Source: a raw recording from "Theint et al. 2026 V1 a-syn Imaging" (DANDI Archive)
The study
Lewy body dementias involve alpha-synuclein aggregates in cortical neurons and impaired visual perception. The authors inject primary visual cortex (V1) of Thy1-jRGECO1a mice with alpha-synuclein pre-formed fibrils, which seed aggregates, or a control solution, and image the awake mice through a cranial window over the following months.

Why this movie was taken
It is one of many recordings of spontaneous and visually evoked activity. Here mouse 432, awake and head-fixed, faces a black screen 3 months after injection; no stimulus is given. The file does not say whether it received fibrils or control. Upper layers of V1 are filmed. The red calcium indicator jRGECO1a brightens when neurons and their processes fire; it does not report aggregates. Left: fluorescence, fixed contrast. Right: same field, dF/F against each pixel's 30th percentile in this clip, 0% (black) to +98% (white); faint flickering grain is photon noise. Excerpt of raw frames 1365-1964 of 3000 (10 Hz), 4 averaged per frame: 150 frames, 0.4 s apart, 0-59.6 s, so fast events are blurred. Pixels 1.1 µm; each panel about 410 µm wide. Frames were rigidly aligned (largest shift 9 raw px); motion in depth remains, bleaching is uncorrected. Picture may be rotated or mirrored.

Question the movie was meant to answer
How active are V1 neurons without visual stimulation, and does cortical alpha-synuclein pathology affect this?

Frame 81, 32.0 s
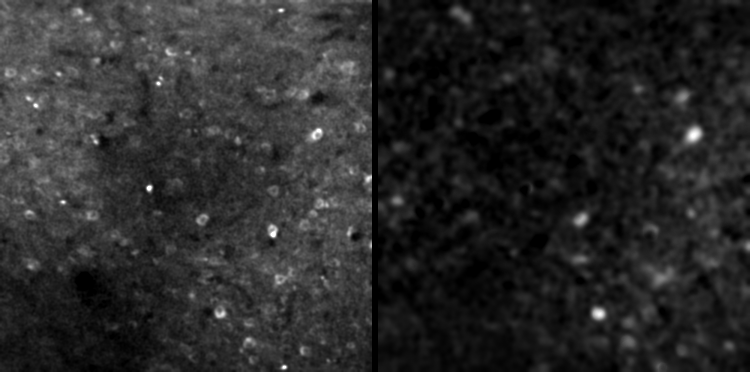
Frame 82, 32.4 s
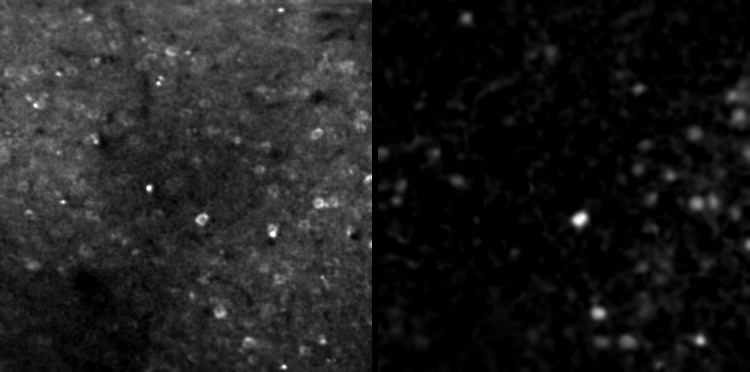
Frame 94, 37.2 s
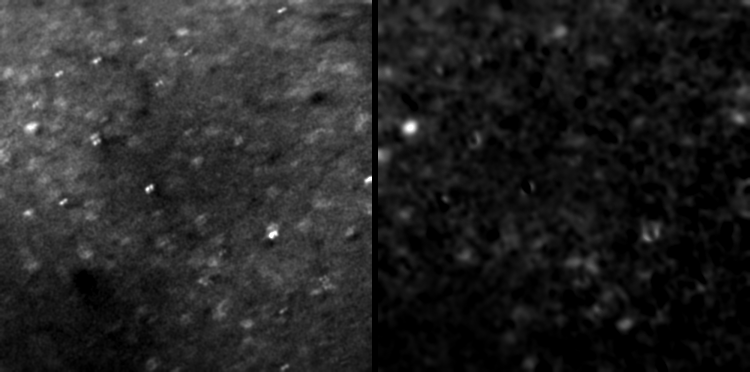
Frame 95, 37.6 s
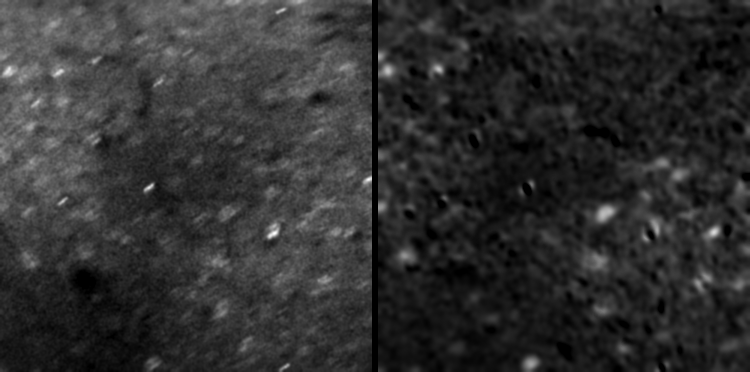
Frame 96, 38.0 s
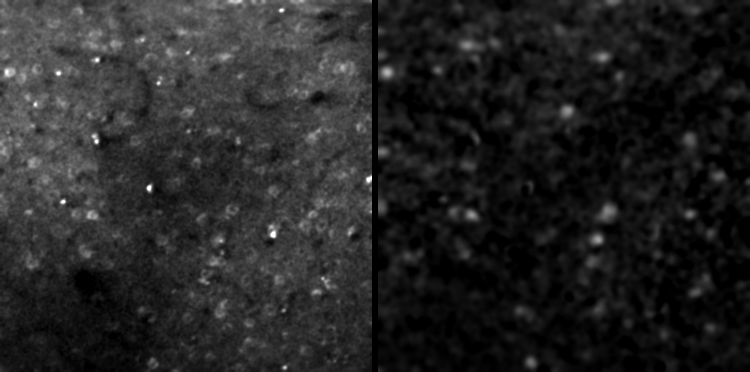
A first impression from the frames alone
One neuron bursts repeatedly as the surrounding network falls silent. Seen: the cell that exceeds the display limit at 32.4 s and the cell that does so at 44.0 s lie at the same position. The notes describe them separately. On both occasions its signal strengthens while the neuropil collapses to or below baseline. The notes also record a central cell beyond the limit at 36.0 s, probably this one. Inference: it may be out of phase with population drive, a 'soloist' that is released when shared input or inhibition ends. Chance is possible with so few bursts, and a low local baseline in this darker part of the field could inflate dF/F.

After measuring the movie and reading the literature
One cell's three bursts each preceded a lull
One visual cortex cell burst strongly three times in about twelve seconds, each time starting as the surrounding signal rose and just before other cells' activity dipped, but three bursts in one minute cannot show whether it is truly out of step with its neighbours.

The deciding test, this cell's coupling over the full recording, could not be run: only one minute with three bursts is available. Within it, the proposed 'release by silence' is not supported, though one odd timing relation remains.

The bursts are real and from one cell. The same sharp soma brightens at 32.4, 36.0 and 44.0 s, by 97, 118 and 135%, with or without neuropil correction. The field is aligned, so the dark-background worry can be set aside.

The signal strengthens while neuropil falls in 2 of 3 bursts. Neuropil rises at all three onsets, two of them one frame before those falls; the 36.0 s burst peaks while neuropil rises. The other cells' mean rises at only 2 of 3 onsets. A cell released by silence should start in the fall; this one did nothing in the trough at 42.8 s. Starting on a neuropil rise is ordinary: 179 of 273 events here do so.

Overall coupling is weak and unstable: -0.07 with neuropil, -0.16 with other cells, changing sign between halves and vanishing without the bursts. Random placement gives P 0.14 and 0.06; bursts planted on troughs would have given 0.0001.

Several measurements lean the reader's way. The two cited peaks sit lower than circular shifts predict (p 0.047 neuropil, 0.013 population), and this cell supplies 2 of only 6 large events, of 47, that peak in the lowest quarter of neuropil. In the frame after all three onsets population activity is at or below the 11th percentile, true of 1 of 41 such cells here and 0 of 87 in five other movies, while neuropil usually stays raised after an onset. The next-frame correlation (-0.33) beats 20,000 random placements. But lag and cut-off were picked after looking, the neuropil version is weaker, and burst 2's change is tiny. This points to bursts preceding a lull, which is a lead and not a result.

Averaging, projection and excerpting matter. Four-frame averaging hides order within 0.4 s and makes a burst spanning two frames look as if it grows during a fall. The excerpt limits the sample to three bursts, and its percentile baseline only scales dF/F. Mild blur at onset frames 81 and 91 may have shifted their neuropil values.

What is seen is the burst timing; inhibition, cell type and fibril status are untested. The cell could not be found in this mouse's other recordings. Nearest opened paper: PMC6557841, which describes weakly coupled neurons in mouse V1. The source paper was unreadable. Nothing beyond the lull lead is left as new.

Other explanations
1. Anti-phase cell 'released' when shared drive or inhibition ends (about 0.06). For: the low-peak figures above. Against: neuropil rises at 3 of 3 onsets; the trough at frame 108 evoked nothing (0.00). The method would detect three bursts planted on troughs (P 0.0001). Inhibition was not measured.
2. Bursts that consistently precede a population lull (about 0.2). For: 3 of 3 bursts, unique among 41 cells here and 87 elsewhere; 0 of 149 shifts gave a lower next-frame level; next-frame r -0.33, below all 20,000 random placements; survives dropping any one burst (-0.23 to -0.33) and the motion period. Typical events show the opposite, with neuropil still raised one frame after onset (z 3.35). Against: lag and cut-off were chosen after looking; nine lags were scanned; neuropil version P 0.003 does not survive correction for 43 cells; two other cells reach z <= -3 at other lags; three bursts only; burst 2's population change is tiny (-0.001 to -0.015).
3. Indicator lag: firing stopped at onset and calcium lingered (about 0.05). Against: the decay-corrected signal is larger at frames 82 and 111 than at onset. Order within a 0.4 s frame is unresolved.
4. Bursts made by display, low baseline, motion or neuropil subtraction (about 0.02). Against: visible in raw fluorescence, aligned, unchanged by correction. Small depth motion could still affect the neuropil values at frames 81 and 91.

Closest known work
Nearest: PMC6557841 (opened, passages), two-photon imaging of mouse V1: pyramidal cells range from weakly coupled soloists to strongly coupled choristers in spontaneous activity. Same area and method. Differs: population statistics, no fibril model, no cell whose bursts precede a lull.
PMC13171287 (opened, passages): macaque V1/V4; some cells with coupling near zero still change firing strongly between ON and OFF states. Differs: species, electrodes.
PMC11934222 (opened, passages): rat frontal cortex; minority of anticorrelated pairs in non-REM sleep, arising within UP states; cites DOWN-state spiking in some neurons. Differs: sleep, pairs, area.
PMC8643497 (opened, passages): fibril-seeded mice, somatosensory cortex; pairwise correlation higher during whisking, unchanged when stationary. Differs: area, measure.
PMC7224697 (not opened; search text): population coupling differs between cells.
Left as new: only the untested lead that bursts precede a lull.

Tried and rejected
Zero-lag coupling with circular shifts; lags -4 to +4; motion frames excluded; each and all bursts dropped; decay correction; random burst placement with planted anti-phase and in-phase controls; the placement test on 43 multi-burst cells (zero-lag P <= 0.05 in 1, next-frame P <= 0.01 in 2); next-frame level for every cell with three or more events in six movies; regional and bright-spot check of the dip; field matching with rotation and mirroring. Lag scans by circular shift gave more low cells than expected in several movies, so that null is too lenient and was not relied on. Multi-burst cells with two low-neuropil peaks: 1 of 10 here (0.98 expected), and in the others 2 of 5 and 1 of 3 in two movies, none in three.

